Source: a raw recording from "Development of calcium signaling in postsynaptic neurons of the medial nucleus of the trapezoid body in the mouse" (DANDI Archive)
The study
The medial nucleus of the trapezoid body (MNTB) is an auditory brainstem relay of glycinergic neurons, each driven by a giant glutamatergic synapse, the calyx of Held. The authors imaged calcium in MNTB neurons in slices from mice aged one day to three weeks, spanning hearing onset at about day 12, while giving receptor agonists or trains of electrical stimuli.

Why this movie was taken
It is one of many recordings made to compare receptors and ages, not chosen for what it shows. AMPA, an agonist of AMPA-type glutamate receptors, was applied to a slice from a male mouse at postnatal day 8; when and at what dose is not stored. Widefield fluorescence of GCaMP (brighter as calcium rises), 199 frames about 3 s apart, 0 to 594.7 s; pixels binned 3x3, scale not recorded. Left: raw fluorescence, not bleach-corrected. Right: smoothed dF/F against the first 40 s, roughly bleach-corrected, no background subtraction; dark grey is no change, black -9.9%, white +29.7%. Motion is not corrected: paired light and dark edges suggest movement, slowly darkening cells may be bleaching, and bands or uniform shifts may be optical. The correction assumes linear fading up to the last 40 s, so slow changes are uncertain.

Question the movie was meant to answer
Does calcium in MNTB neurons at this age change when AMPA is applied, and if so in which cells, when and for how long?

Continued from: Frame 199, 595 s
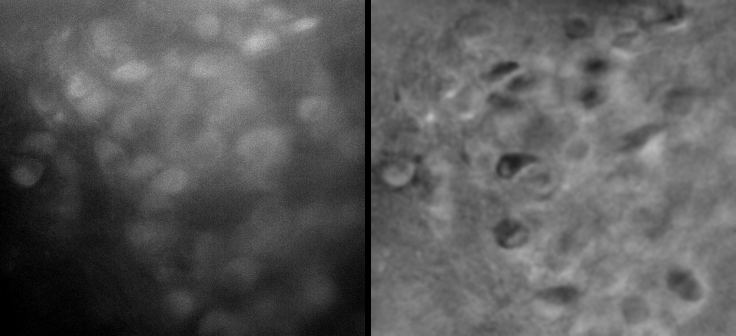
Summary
MNTB principal neurons are normally driven by the calyx of Held, whose glutamate opens AMPA receptors. Bath AMPA bypasses the calyx and should depolarize the neurons, so that calcium enters, probably mainly through voltage-gated channels, until extrusion and buffering win. Here the neurons were quiet until about 78 s, when one soma at the edge of the group began loading, reaching about +7%; a deeper soma rose weakly from about 96 s. The first had lost about a third of its excess when, at 147-153 s, almost the whole field began to rise together. A triangular neuron and a soma beside the deeper one stood out first and exceeded +20% by 180 s. The tissue averaged about +20% around 204 s, suggesting that out-of-focus somata and neurites also loaded. As early responders faded, central neurons brightened from about 216 s, and neurons on the dimmer flank and in the upper centre from about 267 s, peaking at 290-340 s. Recovery then dominated and slowed into a tail lasting minutes, probably as desensitization, channel inactivation or washout reduced entry, and the signal still averaged about +8% at the end. Repeated brief dark bands at the field edges were optical. The tissue moved sideways mainly during the rise, between about 165 and 250 s, and later slid partly back.

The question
The movie answers partly. Calcium rose in many, but not all, visible neurons. A shared onset at about 150 s was followed by a field-wide peak near 204 s and by individual late peaks up to about 340 s. The clearest evidence is the flat baseline at 0-75 s against the bright triangular neuron and the soma beside the deeper one at 180 s; by 405 s both had fallen to about half of their peak. Attribution to AMPA is likely for the rise at 150 s, because four other AMPA recordings and one NMDA recording of this dataset start their steep rise at about 145-156 s. It is unlikely for the two somata active at about 80-100 s. It remains unproven, since application time and dose are missing and no receptor blocker was used. Movement prevents calling the dark cells non-responders. Recovery was incomplete: about 40% of the peak remained at 595 s, in the raw fluorescence as well, though a slow focus or light change could contribute.

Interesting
1. Neurons stood out at different times although the field began rising almost together, and early responders faded while others were still loading. This could reflect different thresholds, receptor numbers or depths, or synaptic relay; a drug front sweeping across the group fits less well. I am fairly confident of the order, but not of its cause. Co-applying a fluorescent tracer would map drug arrival; repeating with tetrodotoxin, then calcium-channel or calcium-permeable AMPA receptor blockers, would separate relay from direct responses and identify the entry route.

2. The tissue shifted by about a tenth of a soma width during the calcium rise, unevenly from place to place, and then slid partly back while paired light-dark edges persisted to 595 s. The timing fits swelling through ion and water entry during sustained receptor activation, an early excitotoxic-like change, but drift set off by the solution exchange is equally possible. Confidence is moderate for the timing and low for the cause. Volume stacks with a calcium-insensitive marker, plus vehicle and AMPA-blocker controls, would decide.

3. Two somata loaded about a minute before the rest. They may have been spontaneously active or unhealthy, and another AMPA slice of the same age also had isolated early rises. Confidence that they preceded the drug is moderate. Long vehicle-only recordings with tetrodotoxin would show whether such activity arises without AMPA.

4. Tissue between somata rose strongly before the flank somata peaked. Dendrites, calyces or out-of-focus cells could contribute. The rise is fairly secure, its source is not. Two-photon imaging with GCaMP restricted to principal neurons or calyces would resolve it.

